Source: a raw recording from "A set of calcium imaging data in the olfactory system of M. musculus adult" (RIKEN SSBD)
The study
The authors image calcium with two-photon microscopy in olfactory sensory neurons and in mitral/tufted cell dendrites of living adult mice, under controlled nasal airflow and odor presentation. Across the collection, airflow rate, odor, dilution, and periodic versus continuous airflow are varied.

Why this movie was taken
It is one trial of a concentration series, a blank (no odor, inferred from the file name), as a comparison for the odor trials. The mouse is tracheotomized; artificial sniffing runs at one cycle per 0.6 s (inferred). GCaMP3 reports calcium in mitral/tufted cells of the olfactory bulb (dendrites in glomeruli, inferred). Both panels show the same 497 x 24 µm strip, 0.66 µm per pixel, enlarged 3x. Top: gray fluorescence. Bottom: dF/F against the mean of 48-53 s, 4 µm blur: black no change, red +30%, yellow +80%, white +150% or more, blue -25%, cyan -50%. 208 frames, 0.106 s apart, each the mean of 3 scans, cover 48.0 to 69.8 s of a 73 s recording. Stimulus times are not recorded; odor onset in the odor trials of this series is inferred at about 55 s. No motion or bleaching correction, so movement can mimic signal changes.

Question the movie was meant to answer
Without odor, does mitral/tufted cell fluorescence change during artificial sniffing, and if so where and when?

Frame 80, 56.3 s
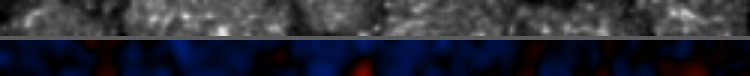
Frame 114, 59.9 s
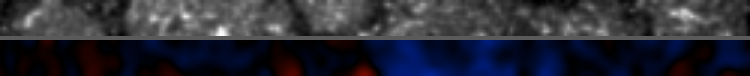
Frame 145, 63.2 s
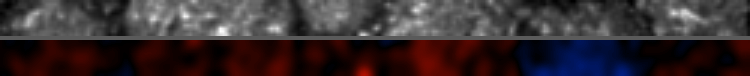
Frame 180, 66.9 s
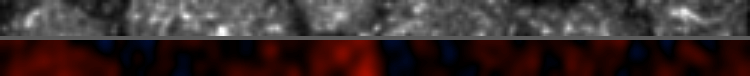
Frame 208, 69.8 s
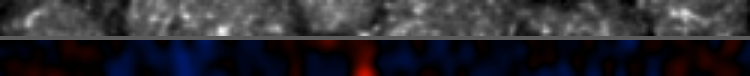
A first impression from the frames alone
Paired undershoot: the neighbour is suppressed although it barely shared the step. Seen: after the end glomerulus loses its elevation, both tufts fall below their means from about 61.5 s to 66.4 s. The neighbour lies roughly 4-13% under its own mean even at its peaks, while both keep beating. The neighbour had only two enlarged beats at the step, so its own earlier activation is a weak explanation for its low level. At 63.2 s the next tuft along is above its mean while the neighbour stays below. Established elsewhere: periglomerular and short-axon cells link glomeruli. Inference: delayed inhibition recruited by the active glomerulus, or a shared loss of input, could do this.

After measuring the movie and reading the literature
Two adjacent glomeruli dim together after shared activation
In one mouse olfactory bulb trial labelled as odor-free, two neighbouring glomeruli (the bulb's input modules) out of six in view brightened together for about six seconds and then dimmed together for about five; the timing suggests a shared change rather than one silencing the other, but the cause was not tested.

The tests that would settle the cause could not be run: there are no repeat trials, valve times, structural channel, input imaging or drug data. What follows is one event in 1 of 1 trial, in 2 of 6 glomeruli.

Each glomerulus brightens once per artificial sniff (0.599 s). From about 61.7 to 66.4 s the neighbour of the bright end glomerulus falls to -19.8% and the end to -9.4%, while the next tuft stays at -0.7%. None of the other four glomeruli falls below -5.8% over eight cycles. All 21 blocks of the neighbour fall, and the dip survives changes of baseline, region and gamma. Beating continues at 0.70 and 0.91 of its former size.

Could processing have made it? Gaussian blur, three-scan averaging and a fixed baseline cannot dim two glomeruli and leave the next one flat; clipping is negligible. The excerpt omits the first 48 s, so how unusual such dips are is unknown. Sideways drift is under a quarter pixel. A local focus or optical change is unlikely but open, because the neighbour's loss is close to a uniform gain of 0.77.

The reader's framing needs correction. The neighbour shared the step, rising at the same moment by about 13% for two cycles, and averaging 6% up until 61 s against 19% for the end. Within the step the two rise and fall together (r = 0.69, 10 cycles). If the active end glomerulus were inhibiting its neighbour, suppression should appear during those six seconds; instead it came as the end collapsed. Timing therefore favours the reader's second option, a shared loss of drive, over delayed inhibition. That is inference from timing.

Several measurements go against a simple shared drive. The less activated glomerulus fell further. Recovery at 66.55 s also appears in the first glomerulus and beside the next tuft. The neighbour dipped for one cycle at 50.4 s without a step. The dim gap between the pair falls too. A network-state change is therefore a serious rival. An odor-like or valve-linked origin rests only on agreement with the inferred odor onset.

The nearest paper I opened links suppressed mitral/tufted calcium signals mainly to reduced glutamate (PMC8059884); another finds strong lateral inhibition scarce and independent of distance (PMC6367436). Only the paired undershoot in a nominal blank was not found in print, and the source paper was not accessible. The practical value is a caution: this one blank is not flat at the inferred odor time, so it may be a poor zero for the series.

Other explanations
1. Network-state fluctuation or broad common inhibition (interneurons, cortical feedback), unrelated to any stimulus. About 0.27.
FOR: field-wide recovery; stepless dip at 50.4 s; brief dips in the next tuft and third glomerulus near 61-62 s; the trial is labelled blank.
AGAINST: the sustained dip is confined to 2 of 6 glomeruli and is far deeper and longer than any earlier fluctuation; it starts as the step ends.

2. Delayed lateral inhibition from the end glomerulus onto its neighbour (the reader's inhibition branch). About 0.13.
FOR: the neighbour's dip is out of proportion to its own step; it falls one to two frames after the end; next-cycle correlation within the step is weakly negative (-0.26, 9 pairs, not meaningful alone).
AGAINST: the neighbour was raised during the 6 s of end activity and sank only as the end fell; same-cycle correlation is positive; the end dips too; strong lateral inhibition was scarce and independent of distance up to 1 mm in PMC6367436.

3. Axial focus shift or local optical/blood-volume gain change. About 0.10.
FOR: near-uniform gain of 0.77; pure gain is not excluded by beat size (ratio difference -0.10, CI -0.22 to 0.01; end 0.00); the dim gap falls too; no structural channel.
AGAINST: texture kept, next tuft gain 1.00, smooth drift, abrupt transitions; the neighbour's beat is delayed by 7.8 degrees (CI 1.4-14.3), about 13 ms, a small effect.

4. Bleaching, detector drift or clipping: excluded by recovery, flat controls and clipping fractions.

About 0.05 is left for anything else.

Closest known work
Nearest opened: PMC8059884 (opened in passages). Glutamate and calcium imaging of mitral/tufted dendrites; suppressive calcium responses nearly always with reduced glutamate. Same: mitral/tufted glomerular signals falling below baseline. Differs: delivered odors, averaged trials, suppression scored from odor onset to 0.5 s after offset. Left as new: only a paired, seconds-long undershoot after a step in a nominal blank, seen once.

PMC11908152 (opened in passages): mitral/tufted glomeruli excited and suppressed by odor in the same field, suppression growing with excitation. Differs: awake, delivered odor, no paired undershoot in a blank in the passages read.

PMC6367436 (opened in passages): lateral inhibition is sparse, with no dependence on distance up to 1 mm; argues against assuming the adjacent glomerulus is the source.

PMC3610170 (opened in passages): odor responses respect glomerular borders; shared fluctuations follow sniffing.

PMC4585128 (opened, no passage matched) and PMC8127944 (opened in passages): nothing matching.

PMC3578271 (abstract only, not opened): juxtaglomerular cells code odor offset.

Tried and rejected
In-plane motion: sub-pixel registration in five regions, at most 0.25 px. Single-process artefact: 21 of 21 blocks of the neighbour dip. Baseline, ROI or gamma choice: the dip survives all tried. Clipping: negligible. Ordinary slow fluctuation: the other glomeruli never go below -5.8% over 8 cycles. Spill from the end: the neighbour's dip is deeper, though the dim gap also falls. Pair-specific recovery, which my first draft implied: rejected, it is field-wide. Fall order as proof of causation: rejected; one to two frames, and the estimate moves with the window (61.60 or 61.70 s for the end), so the zero-width resampling interval is not to be trusted. Step size against dip size across trials: not possible.

